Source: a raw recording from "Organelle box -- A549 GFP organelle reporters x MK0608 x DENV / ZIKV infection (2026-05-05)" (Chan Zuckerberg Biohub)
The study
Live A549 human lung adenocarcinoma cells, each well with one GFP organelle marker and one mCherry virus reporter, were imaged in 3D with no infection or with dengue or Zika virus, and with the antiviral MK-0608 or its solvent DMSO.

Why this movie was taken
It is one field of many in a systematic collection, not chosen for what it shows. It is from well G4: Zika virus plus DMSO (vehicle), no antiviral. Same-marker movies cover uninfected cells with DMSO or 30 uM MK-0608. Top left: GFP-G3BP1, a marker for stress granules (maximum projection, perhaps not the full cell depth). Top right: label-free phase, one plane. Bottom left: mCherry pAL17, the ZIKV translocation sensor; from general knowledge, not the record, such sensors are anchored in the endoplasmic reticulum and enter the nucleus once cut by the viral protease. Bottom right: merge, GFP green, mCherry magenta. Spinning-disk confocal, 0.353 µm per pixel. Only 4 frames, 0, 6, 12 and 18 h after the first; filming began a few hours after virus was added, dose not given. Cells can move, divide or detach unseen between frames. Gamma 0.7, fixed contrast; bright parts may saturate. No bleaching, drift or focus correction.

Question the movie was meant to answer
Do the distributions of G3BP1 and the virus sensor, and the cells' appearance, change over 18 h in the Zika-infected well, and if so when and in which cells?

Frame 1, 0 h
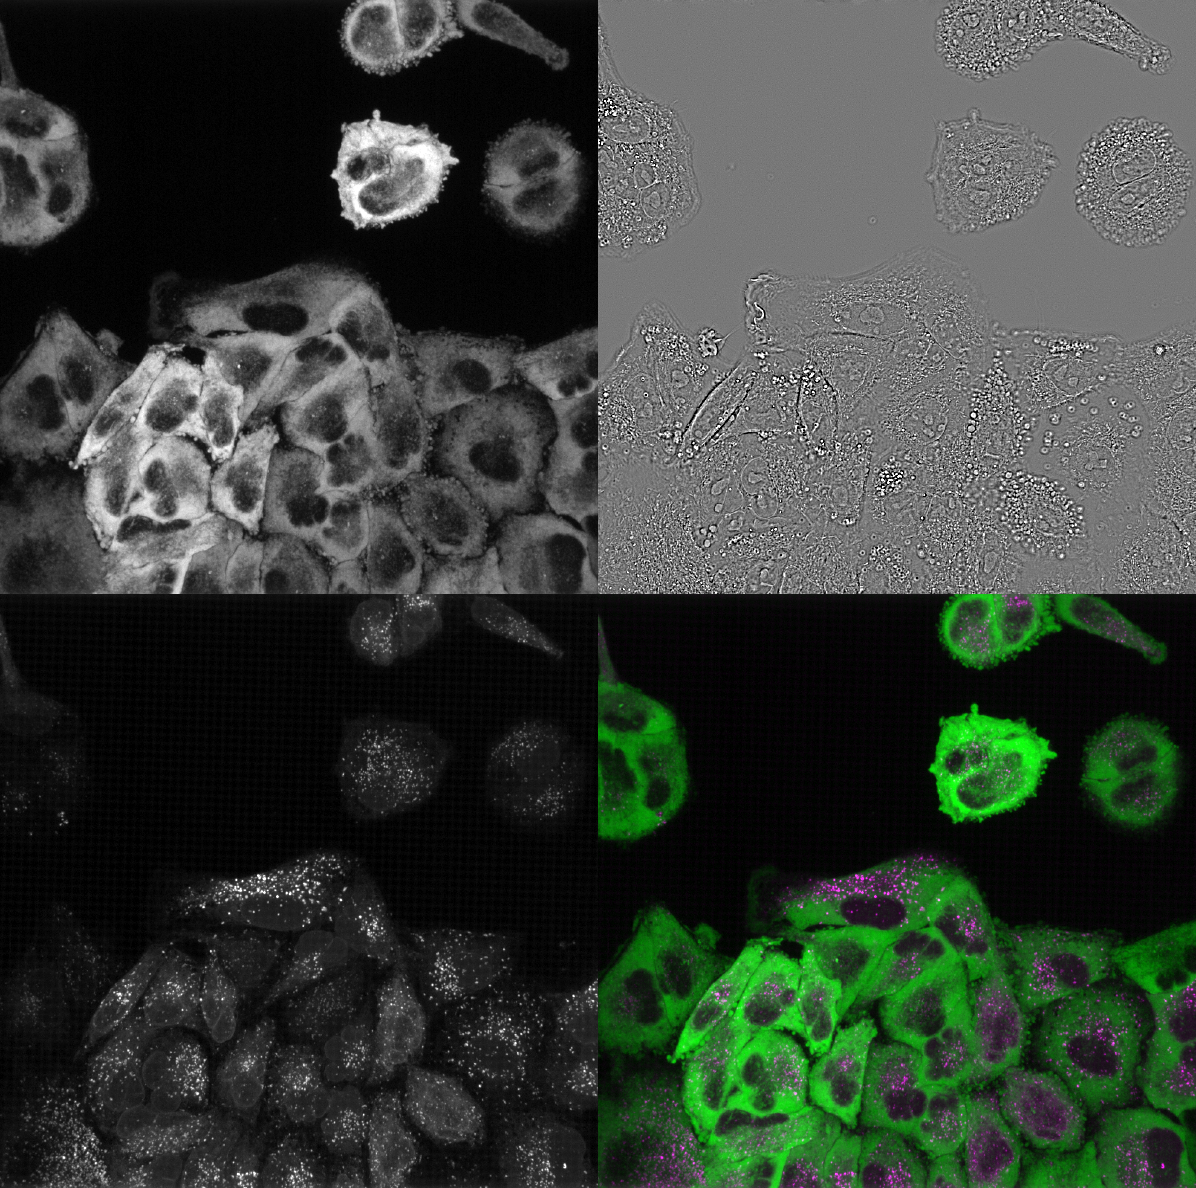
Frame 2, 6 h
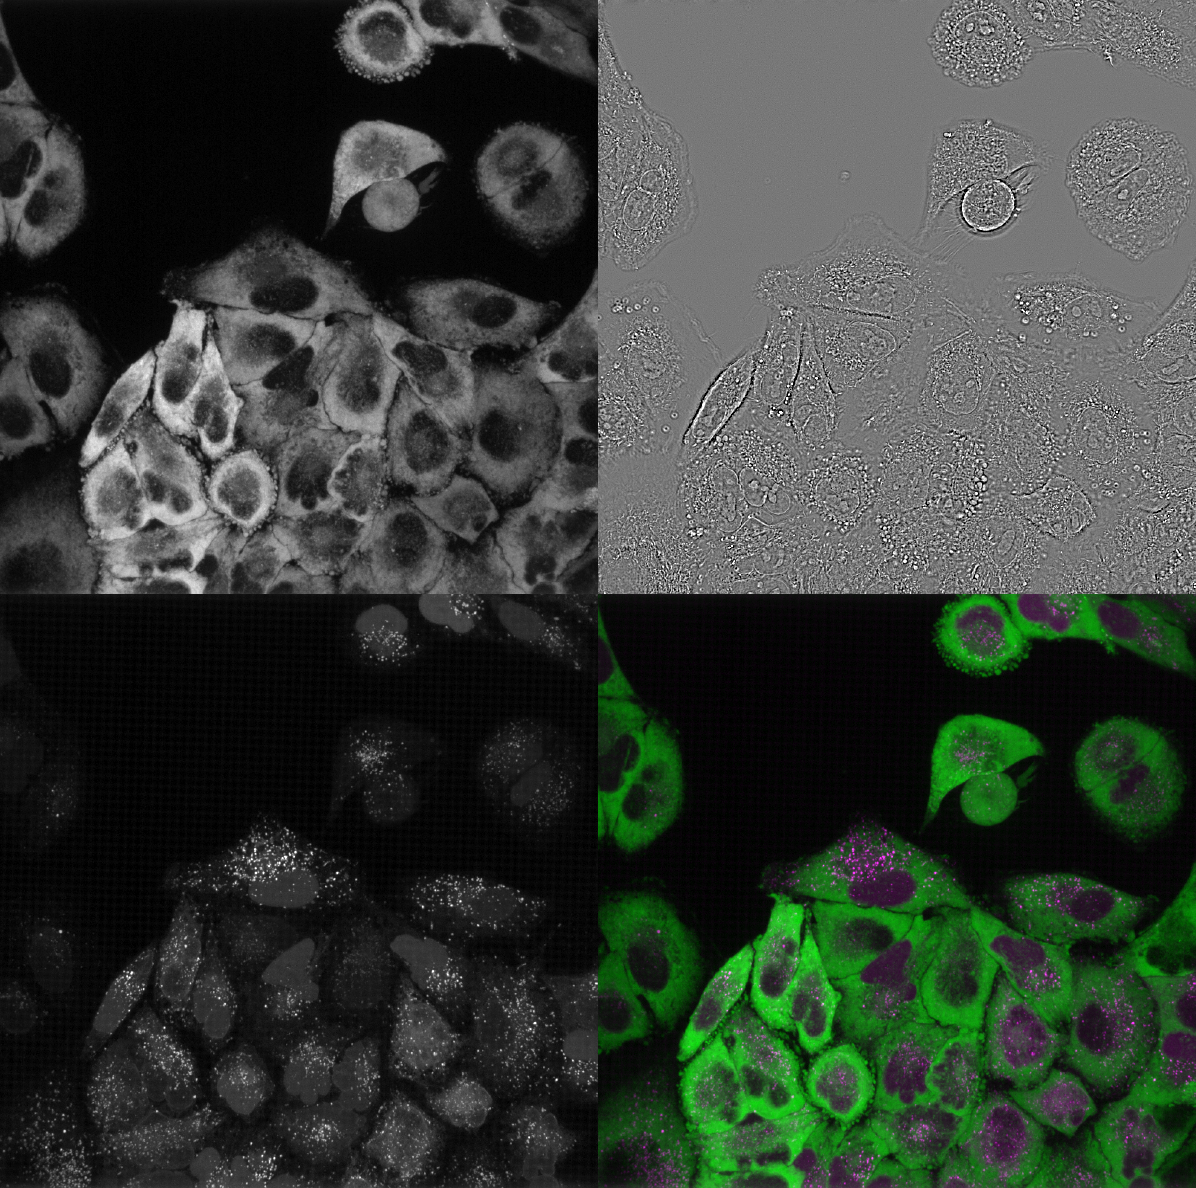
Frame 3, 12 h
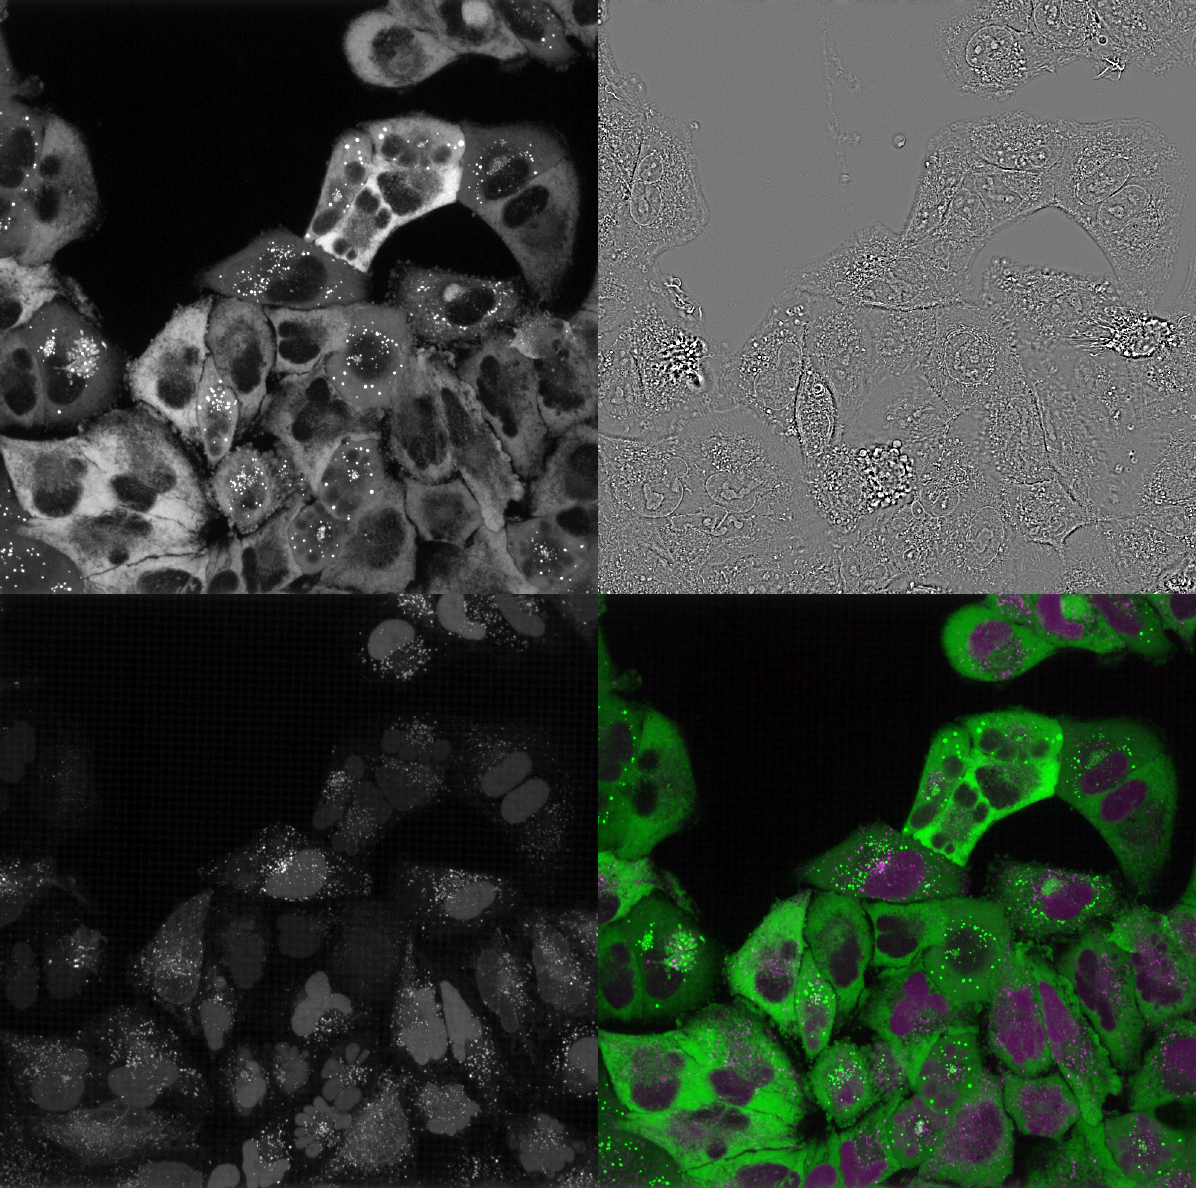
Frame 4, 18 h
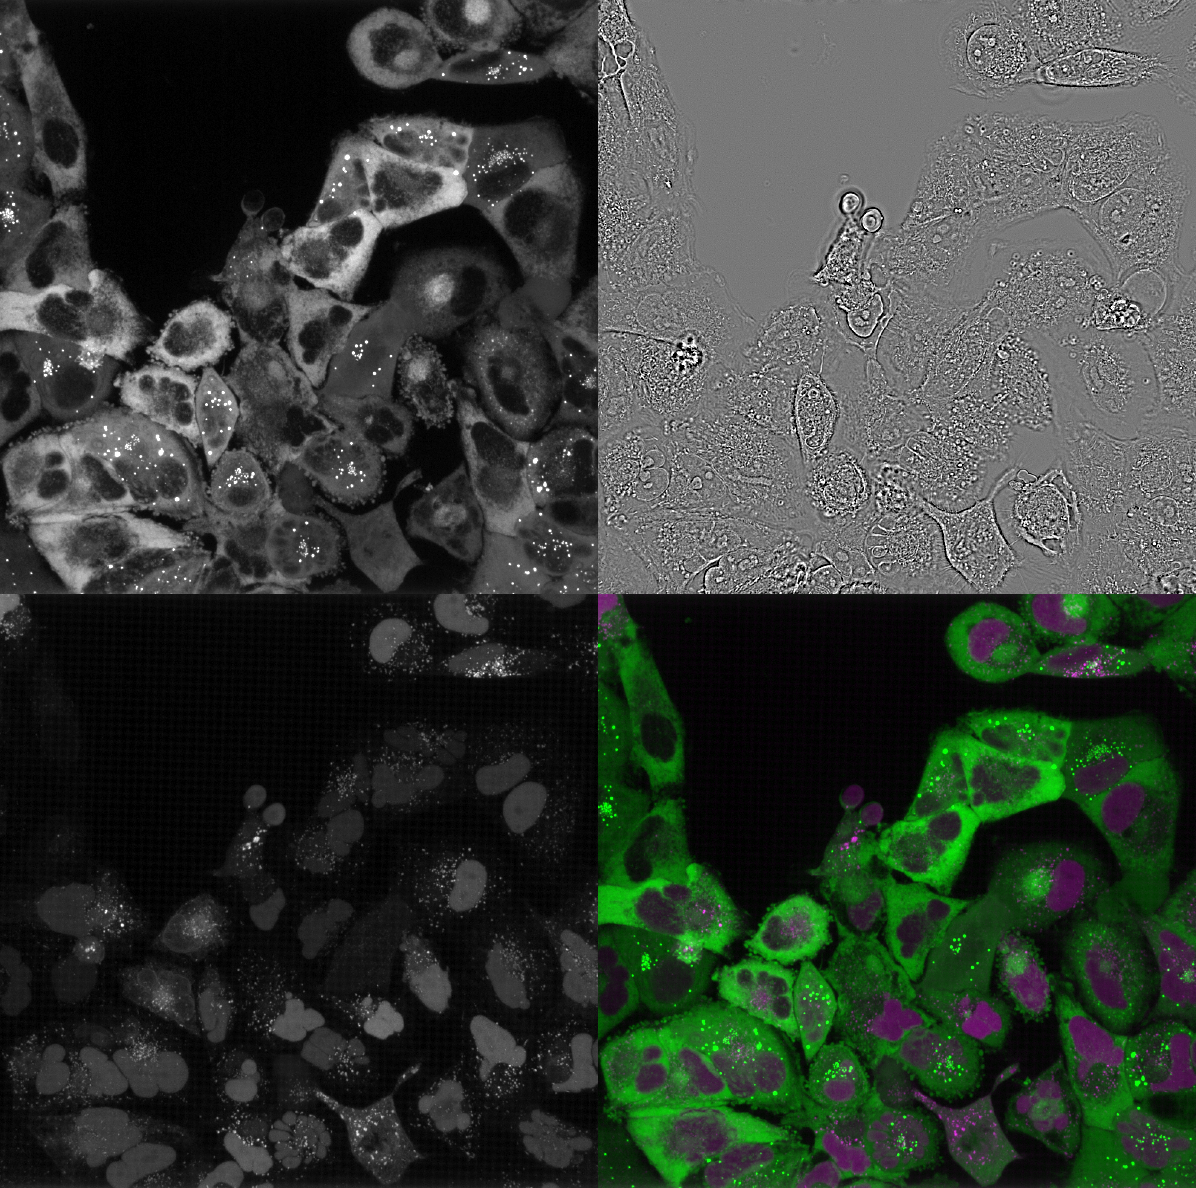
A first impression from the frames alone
A smooth juxtanuclear G3BP1 mass, distinct from the scattered foci, persists and appears in more cells. At 12 h a few cells hold one diffuse, rounded G3BP1 mass against the nucleus. By 18 h similar masses are clear in more cells, mostly with sensor-filled nuclei and few or no scattered foci. In the cell below the arch, the mass appears larger at 18 h while most scattered foci around it have gone. Stress granules are normally multiple, sharp and scattered, so this looks like a second G3BP1 state. It might be G3BP1 held at a perinuclear Zika replication compartment, an aggresome, or a thick ER/Golgi-rich region seen in projection. The inverse relation to scattered foci raises the possibility that the mass draws G3BP1 away from granules.

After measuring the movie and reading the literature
Zika-infected cells gather G3BP1 beside the nucleus
In four filmed fields from one Zika-infected well, some lung cells had gathered the stress-granule protein G3BP1 into one mass beside the nucleus by 12-18 hours of filming; no clear example was found in two uninfected movies, and what the mass is was not tested.

The tests that would identify this structure (viral RNA, ER, vimentin, photobleaching, z-stack) cannot be run on these movies, so what follows establishes a pattern, not a mechanism.

G3BP1 normally fills the cytoplasm and, under stress, condenses into small granules. The first reader noticed a rounded mass against the nucleus in Zika-infected A549 cells. It is there. In four named cells it peaks at 2.9-7.0 times local cytoplasm, unsaturated. With labels hidden, 34 of 314 candidate crops from four Zika fields, and 0 of 77 from two uninfected movies, were scored as definite. After discarding three doubtful ones, none were at 0 or 6 h, 12 at 12 h and 19 at 18 h. The rise holds in three fields; in G4_6 sightings fell from 5 to 2. Faint masses occurred in uninfected movies too (4 of 24). The Zika fields are one well, so this is repetition, not replication, and cells were not counted.

The most telling feature rests on two cells, the only ones traced. In the arch cell the zone beside the nucleus held about half the surrounding G3BP1 at 6 h, then over four times as much at 12 and 18 h. The G4_2 cell did likewise, more gradually (about 0.6, 1.7 and 7 times). Maximum projection does not add thickness, but it may miss depth, focus was not corrected, and it can merge granules into a smooth-looking mass; some masses are indeed lumpy. So 'smooth' is only partly apt.

My preferred explanation, about 60%, is G3BP1 held at or around the one-sided Zika replication compartment, which in A549 is vimentin-caged and aggresome-like. The nearest known result is G3BP1 colocalising with dsRNA and NS5 in fixed Huh7 cells (PMC6613768). Against it: RNase L-knockout A549 showed no G3BP1 enrichment in Zika replication organelles; the sensor is not consistently raised in the mass; and most masses are smaller than published compartments.

The proposed trade-off with granules is not general. The arch cell loses its foci (93 to 16, or 28 to 0 at a strict threshold) as its mass grows. But 12 of 31 masses had four or more sharp granules nearby, allowing for neighbours, the G4_2 mass became more granular, and the top-edge mass, cut by the frame, lost contrast.

The kind of behaviour is known. What I did not find in print is its live, late onset in A549, with two cells seen going from G3BP1-poor to G3BP1-rich. The deciding test is dsRNA/NS3, eIF3 and vimentin staining in wild-type and RNase L-knockout A549, with photobleaching.

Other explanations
1. Aggresome holding GFP-G3BP1 without viral RNA (about 15%). For: ubiquitin, Proteostat dye and a vimentin cage are reported at this site in Zika-infected A549 (PMC13288479). Against: that paper finds aggresome and replication cluster coincide, so the two are not cleanly separable. Untested here. A tagged, overexpressed protein could also be trapped; the tagging method is not stated.
2. Tightly packed small granules, unresolved (about 15%). For: juxtanuclear granule clusters are common in infected cells, and one G4_2 cell goes from smooth (12 h) to lumpy and very bright (18 h). Maximum projection and reduced size can merge granules at different depths into one smooth-looking mass. Against: the arch-cell mass looks near-uniform at 12 h beside sharply resolved granules. Needs the z-stack.
3. Projection, focus or locally thick cytoplasm (about 5%). Maximum projection does not add up thickness, but it may not span the cell and there is no focus correction, so a change of depth between frames could alter a dim zone. Against: masses are several-fold above cytoplasm and no definite case was scored in uninfected fields processed alike. No volume marker, so not excluded.
4. Dying or rounding cells (about 5%). For: some mass cells are blebbing or retracting. Against: others, e.g. the arch cell, are spread. Not counted.
5. Mass drains granules: not supported as a rule. It fits the arch cell. By the strict threshold, 18 of 31 masses had 0-2 granules nearby, 1 had 3 and 12 had 4-18; windows can include neighbours. The G4_2 cell goes the other way.

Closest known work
Nearest: PMC6613768. 'Opened' means passages read by keyword, not whole papers; no figure could be viewed.
- PMC6613768 (opened): fixed Huh7, 1 day of Zika. G3BP1 strongly colocalises with dsRNA and NS5 and associates with isolated replication complexes (the Fig. 5 caption suggests it shows this). Same: diffuse G3BP1 moves to viral sites. Differs: fixed, other cell type, no onset timing or granules followed in the same cell.
- PMC10830107 (opened): A549 RNase L-knockout, Zika, 24 h; about 10% of infected cells have stress granules and G3BP1 is not enriched in replication organelles. Appears opposite to the best explanation. Differs: RNase L absent, fixed, immunostained G3BP1.
- PMC13288479 (opened): Zika and West Nile make a one-sided, vimentin-caged, aggresome-like replication cluster in A549. Differs: in the passages read, G3BP1 is only a stress-granule marker for West Nile.
- PMC10754076 (opened): live imaging of ER gathering into perinuclear Zika compartments. G3BP1 did not appear in the passages returned.
- PMC12282152 (opened): simian hemorrhagic fever virus brings G3BP1 asymmetrically to dsRNA regions without stress granules, mostly as separate foci. Similar pattern, unrelated virus.
- PMC5915449 (abstract only): progressive perinuclear Zika factory in Vero.
Left as new: the live onset in A549 (12-18 h of filming), with 2 cells followed from dim zone to mass.

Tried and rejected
- First two automatic blob counts gave many hits in all movies, from cytoplasm between nuclei and bright neighbours; not used. The stricter detector still hit controls, so the count rests on label-hidden visual scoring. Granules visible in the crops reveal infection, so blinding was incomplete, and one scorer did it once.
- The three drops were made after unblinding; without them the Zika count is 34 (1, 0, 13, 20 over time).
- The focus count at threshold 0.1 in windows picked up texture and neighbours (29 of 34 masses had 5 or more); replaced by 0.3, which can still include neighbours.
- Loss of foci as a G3BP1 budget was dropped: a maximum projection does not conserve intensity.
- Sensor-filled nuclei per mass were judged by eye only.
- Not done, with few calls left: tracing more than 2 masses back to 6 h, measuring the same zone in uninfected cells, and a per-cell denominator.
- A sixth movie was refused (limit).

